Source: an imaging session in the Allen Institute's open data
# A four-per-second rhythm drives some inhibitory cells of visual cortex and suppresses others in a mouse that has not yet learned its task

For an hour, a mouse sat and fidgeted in front of a striped pattern and largely ignored the changes it was meant to report. The inhibitory neurons of its primary visual cortex were busy all the same. About eight times a minute they fell into a brief shared rhythm of four beats a second. Bouts of rhythm drove one set of cells, commoner toward the surface, and suppressed a smaller, deeper set. In these cells, what looked like a slow visual response was mostly this internal event, set off by the stimulus about a second earlier. Through all of it, the deeper inhibitory cells kept reporting which pattern was on the screen.

## The circuit and the experiment

Inhibitory neurons are a minority in cortex, but they control when and how strongly the excitatory majority fires. Parvalbumin basket cells inhibit cell bodies, and somatostatin cells inhibit dendrites. VIP cells mainly inhibit other inhibitory cells. Neurogliaform cells, common near the surface, spread a slow inhibition over their surroundings. In this four-month-old male, the calcium indicator jGCaMP8s was targeted to all these classes at once. Nothing in the recording tells them apart, so every class assignment below is a guess.

The Allen Institute imaged a column 400 µm wide at eight depths, from 42 to 310 µm, each about 11 times a second. This spans roughly layer 1 to the bottom of layer 2/3. The account covers 447 cell bodies and the neuropil, the mesh of inhibitory axons and dendrites between them. Activity is given as percent change in fluorescence, or in SD, the standard deviation of a cell's own signal over the hour.

The session belongs to the first stage of training in change detection. A stationary grating stayed on the screen and turned through a right angle 312 times, typically every 9 seconds. Licking within a second of a change earned water, and licking too early postponed the change. The mouse licked after 11% of the 287 test changes and after 14% of 42 sham changes, so it showed no sign of knowing the rule. It did lick for all 25 free drops that came with the remaining changes. It ran for only about a minute in total, at a mere 4 cm/s, but rocked its wheel every few seconds.

## 1. The inhibitory network beats at 4 Hz in short bouts

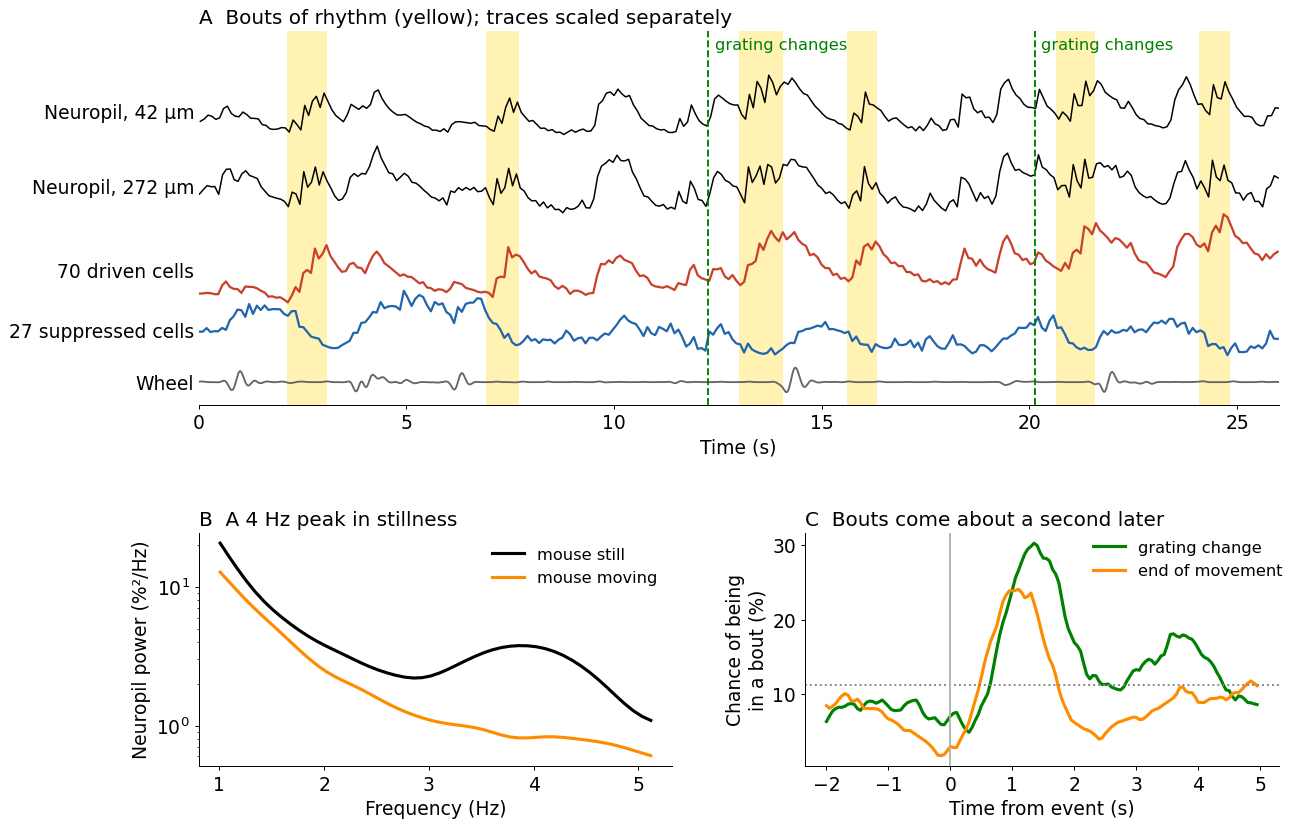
The neuropil broke into rhythm 480 times, in bouts that filled 11% of the session (panel A; the two coloured sets of cells are described in the next section). A typical bout lasted 0.8 seconds and held three beats at 3.9 Hz. Eight bouts in ten lay between 3.7 and 4.2 Hz. The count depends on where the line is drawn: looser and stricter amplitude criteria gave 632 and 374. Random signals with the same frequency content gave fewer than ten at the criterion used here.

The rhythm belonged to stillness (panel B). It occupied 14% of the time when the wheel was at rest, 2% of the time when it moved, and none of the running. All eight depths beat together. Among the 112 cells with the clearest rhythm, nine in ten peaked within a window of 32 ms, an eighth of a cycle.

Breathing or heartbeat could shake the tissue at a similar rate, but the evidence favours neural activity. Shaking should brighten some cells and dim others. Instead, 99% of the 415 cells that followed the beat brightened in step with the neuropil. The small delays between successively scanned depths fitted a true 4 Hz signal and did not fit a faster pulse sampled too slowly. Stray neuropil light may account for the weaker followers, but in 128 cell bodies the swing was more than one and a half times that of their surroundings.

Electrical recordings have described a 3–6 Hz rhythm in mouse visual cortex that is prominent in quiet waking. It is thought to be the counterpart of the human alpha rhythm (Senzai and colleagues, Neuron, 2019), and it has been tied to the loop between cortex and thalamus (Nestvogel and McCormick, Neuron, 2022). The bouts here are probably the same event. If so, each beat may be a volley arriving from that loop and recruiting inhibitory cells throughout the column.

## 2. Bouts drive one set of cells and suppress another

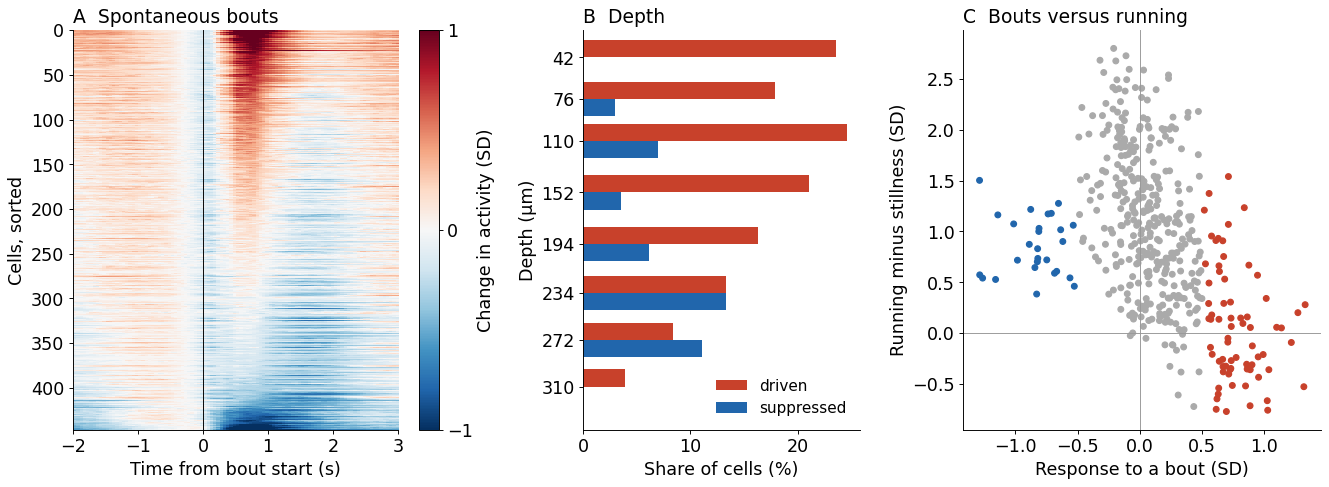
Sharing a beat did not mean sharing a level of activity. In 241 bouts that arose well away from any grating change or reward, 220 cells reliably rose and 128 fell, most of them slightly (panel A). At the extremes, where the shift exceeded half an SD, were 70 driven cells (16%) and 27 suppressed cells (6%). The driven cells typically gained 20% in fluorescence and the suppressed cells lost 29%. A cell kept its role all hour: responses to the earlier and later bouts correlated at 0.96.

The two sets overlapped in depth but leaned opposite ways (panel B). Driven cells made up 21% of the cells in the upper 152 µm, but 7% of those at 272 µm and below. Sixteen of the 27 suppressed cells sat at 234 or 272 µm, and none at the shallowest or deepest level. Across the cortical surface the sets were intermingled. Driven cells more than 300 µm apart were almost as correlated as near neighbours (0.45 against 0.48).

Their opposition outlasted the bouts. Two suppressed cells correlated at 0.50 on average, whereas a driven and a suppressed cell correlated at −0.20. With the mouse still and no bout near, that figure was −0.23. The suppression was not simply the fading of a preceding movement, because about 70% of it remained in bouts surrounded by stillness. Nor did it come from the background: all 27 cell bodies dimmed outright, while the neuropil around 25 of them brightened.

Running exposed a further difference (panel C). It raised the bulk of the population by 1.1 SD, but the driven cells by only 0.07 SD on average, with about half rising and half falling. The driven cells thus form one end of a continuum from rhythm-preferring to running-preferring cells. The suppressed cells stood off that line as a compact group, with only a middling response to running of 0.85 SD. A single scale of arousal does not describe them. This comparison rests on little running, although it held in both halves of the hour.

Bugeon and colleagues (Nature, 2022) identified inhibitory types by gene expression after imaging them. Parvalbumin basket cells, one neurogliaform subtype and one somatostatin type were most active during oscillating states, while most VIP cells and putative Martinotti cells, another somatostatin type, preferred running. Basket and neurogliaform cells are therefore among the candidates for the driven set, with neurogliaform cells the likelier in layer 1. The suppressed cells are harder to place. They might need steady local excitation and lose it when the cortex fires in separate volleys, or the driven cells might inhibit them. Correlations cannot decide between these possibilities.

## 3. A grating change often triggers a bout, which mimics a late visual response

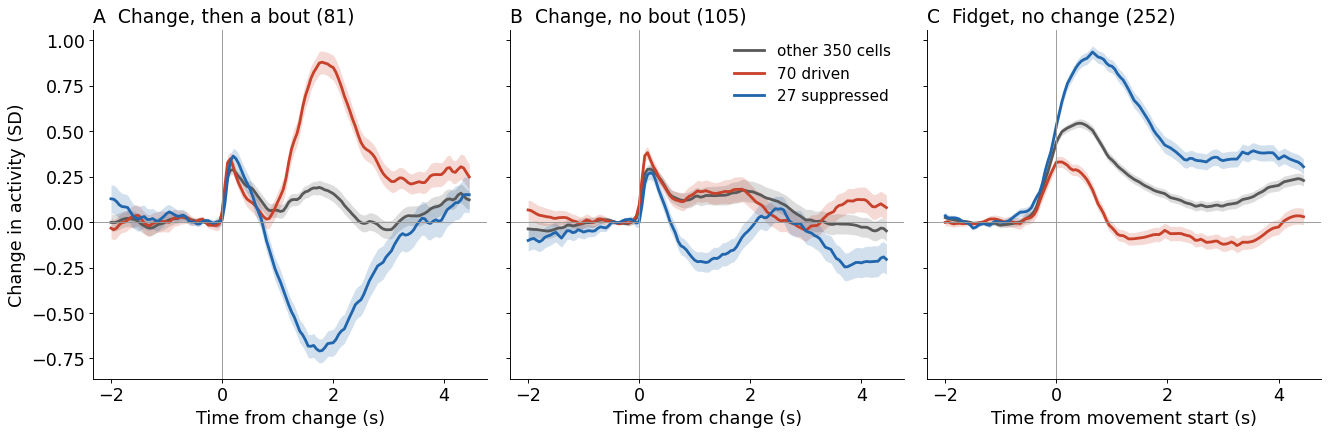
A change of grating first produced an ordinary visual response. Within half a second, 276 cells (62%) were excited, typically by 8%, and 25 were inhibited. The response was the same when the mouse neither moved nor licked, and sham changes evoked none. It was largest at the two deepest levels, about 14%, and at the shallowest, about 10%. Between 76 and 194 µm it averaged only 3%.

Then came a second event. Between 0.5 and 1.5 seconds after an unrewarded change, a bout began on 32% of occasions, against 13% at arbitrary times. In a mouse that had been sitting still, the figures were 37% and 9%. The end of a movement had a similar but weaker effect: a bout followed within 1.5 seconds on 34% of occasions, against 20% by chance. Panel C of the first figure shows both delays.

The driven and suppressed cells answered the change itself alike, each rising by about 0.23 SD. When a bout followed, they then parted, reaching +0.74 and −0.64 SD between one and two seconds after the change (panel A). Without a detected bout they reached only +0.16 and −0.12 SD (panel B). Across the population, a cell's behaviour in spontaneous bouts said nothing about its early visual response (correlation 0.03). It did predict the late response: 0.61 over all unrewarded changes, 0.88 for those with a bout, and 0.22 for those without.

Bouts thus explain most of the late response in the two sets, but only about a third of its variation across all cells. The remaining 350 cells showed a small late elevation with or without a bout, and cells with a large early response tended to stay high.

A cell that seems to have a delayed visual response, or delayed visual inhibition, may nonetheless just be playing its usual part in the rhythm. Visual stimuli evoke such oscillations in electrical recordings too (Einstein and colleagues, Journal of Neuroscience, 2017). One possible mechanism is a rebound, in which the thalamocortical loop rings as a surge of input dies away. That would explain why both a new image and the end of a movement bring on a bout.

## 4. A fidget moves the population more than a new grating does

The mouse's usual movement was tiny, a rock of the wheel by about half a centimetre. Across 252 isolated fidgets, 393 cells (88%) were excited and 11 inhibited. The mean rise was 14%, against 7% after a grating change, or 9% after changes preceded by equal stillness. The suppressed cells responded most, at 0.82 SD, and the driven cells least, at 0.25 SD (panel C above). Fidgets without licking were just as effective as those with it.

Movement, licking and reward together predicted 14% of an average cell's variance in held-out stretches of the session. The gratings and their changes predicted 5%. Shared fluctuation was much larger than either. One pattern, in which nearly all cells rose and fell together, carried 29% of the variance. A second, which set rhythm-preferring cells against running-preferring ones, carried 12%. Accounting for stimuli, behaviour and bouts lowered the mean correlation between cells only from 0.25 to 0.22, so most of their common input remains unidentified.

The population was about halfway to its peak when the wheel first stirred, just before the clear movement marked in the figure. This would fit a central arousal or motor signal, although the body may move before the wheel does. A rival explanation is that the eyes move with each fidget and sweep the stripes across the retina. In its favour, cells with large responses to grating changes tended to have large responses to fidgets (correlation 0.49). Against it, fidgets were equally effective with either orientation of stripes, whereas a sideways glance should mainly disturb vertical ones. Without eye measurements, both explanations remain open.

## 5. Deeper cells hold a steady and specific picture of the grating

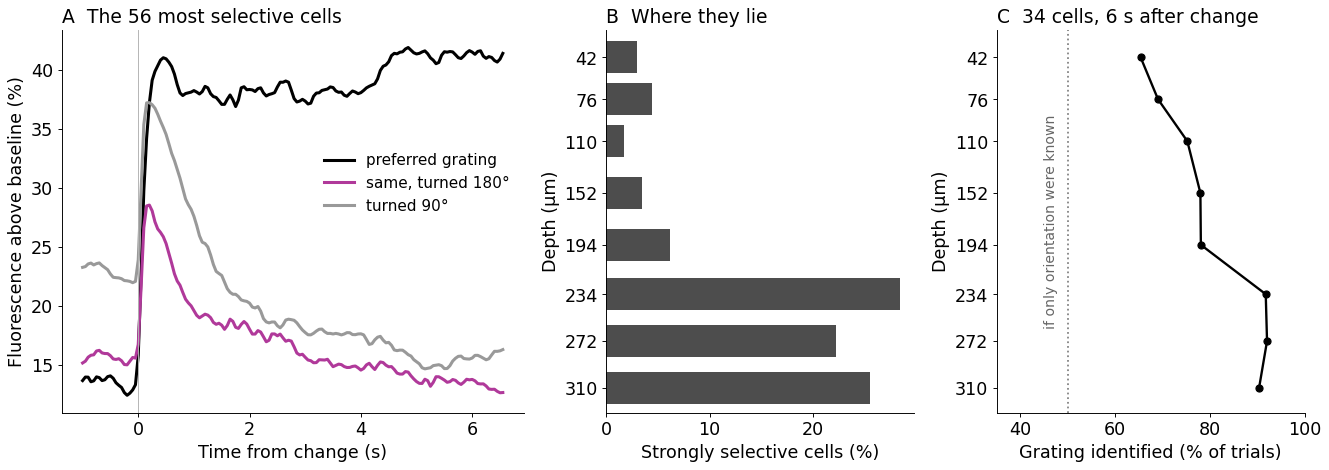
The grating took four angles: 0, 90, 180 and 270 degrees. A stationary grating turned by 180 degrees has the same orientation as before, and presumably differs only in where its light and dark bars fall. Cells that signal orientation alone should treat the two as one. Many of these cells did not.

Three to six seconds after a change, 259 cells (58%) still distinguished among the gratings, most of them weakly. About as many, 241, distinguished at least one grating from its 180-degree twin. In 56 strongly selective cells, the grating accounted for over a fifth of the variation between trials. As a group they responded briefly to any change, but stayed active only for their preferred grating (panel A). On trials not used to choose that preference, they held 40% above baseline for it, 14% for its twin and 16% for the perpendicular gratings. The right orientation alone gave no advantage.

These cells appeared abruptly with depth (panel B). They made up 4% of cells down to 194 µm and 25% from 234 µm downward, a difference that held among cells of similar signal quality. Six seconds after a change, the whole population identified which of the four gratings was present on 96% of held-out trials. A sample of 34 cells managed 65% at the shallowest level and 90–92% at the three deepest (panel C).

The signal did not fade. Accuracy was 98% between 15 and 20 seconds after a change, in the 51 presentations that reached this window. It was 97% during bouts, although calcium is slow enough to bridge a short interruption in firing.

Preferences were lopsided: six in ten strongly selective cells favoured the 90-degree grating. The deep neuropil also told that grating from its twin, with a preference that shifted smoothly across the column. Part of the selectivity therefore probably reflects where the bars fell on this patch of the visual field, and could be as simple as local brightness. A plausible source is steady input from excitatory cells in and near layer 4, many of which are sensitive to the position of light and dark. Inhibition in lower layer 2/3 could then counter excitation in an image-specific way for as long as the image stays.

## 6. Cells with no clear grating response still follow the animal's state

Ninety-one cells (20%), mostly at the upper five depths, had neither a clear fast response to changes nor a sustained preference among gratings. They were not silent. Seventy-nine responded to fidgets, and 89 responded to fidgets, bouts or both, as did virtually every other cell. Running raised them somewhat more than other cells, by a median of 1.2 against 0.8 SD, but fidgets only half as much, 0.23 against 0.49 SD. Forty-two did shift late after a change, when bouts were most common.

Some may be VIP cells, which respond to locomotion and to faint patterns but are often suppressed by strong gratings (Millman and colleagues, eLife, 2020). Others may simply prefer stimuli that were never shown.

Only 39 seconds were recorded before and after the task, when the screen was presumably blank. The population was then about half an SD more active than its hourly mean, and its pattern of correlations moderately resembled that of the whole session (0.37). No bout occurred, where about five would be expected, and the opposition between driven and suppressed cells was absent. The rhythm may thus depend on the standing image. The sample is too short to tell, and the mouse may have been unusually alert at those moments.

## 7. An apparent detection signal mostly reflects the coming lick

On the 31 changes that the mouse answered with a rewarded lick, the population's first rise was larger than on missed changes, 0.47 against 0.27 SD. This looks like a neural sign of noticing, in an animal performing at chance.

The cells started lower before the successful trials and reached about the same level in both cases, 0.22 SD above their mean. Yet the low start does not explain the larger rise, because missed changes that began equally low gave only 0.25 SD. The action is the likelier cause. The wheel moved on all 31 successes, against 39% of misses, and activity also climbs before spontaneous licks. That climb alone would supply over half of the difference, leaving a small, statistically marginal excess. The simplest reading is that these successes were licks that ended a quiet spell and happened to coincide with a change. The first response to missed changes varied little during the hour.

## What this session suggests

In this one mouse, the inhibitory population carried two kinds of signal. Its deeper cells reported the image accurately and continuously, so the failure at the task did not stem from a lack of visual information in this part of cortex. Meanwhile, fidgets and bouts of rhythm shifted activity between different inhibitory cells every few seconds.

One guess is that the delayed bout marks a change that was seen but not acted upon, and that it will recede as the mouse learns to respond. This session cannot establish that. Bouts still followed 23% of successful responses, and a mouse that moves more will have fewer bouts whether or not it has learned anything. Bouts might even increase, since similar oscillations become more common as a grating grows familiar (Gao and colleagues, Journal of Neuroscience, 2021).

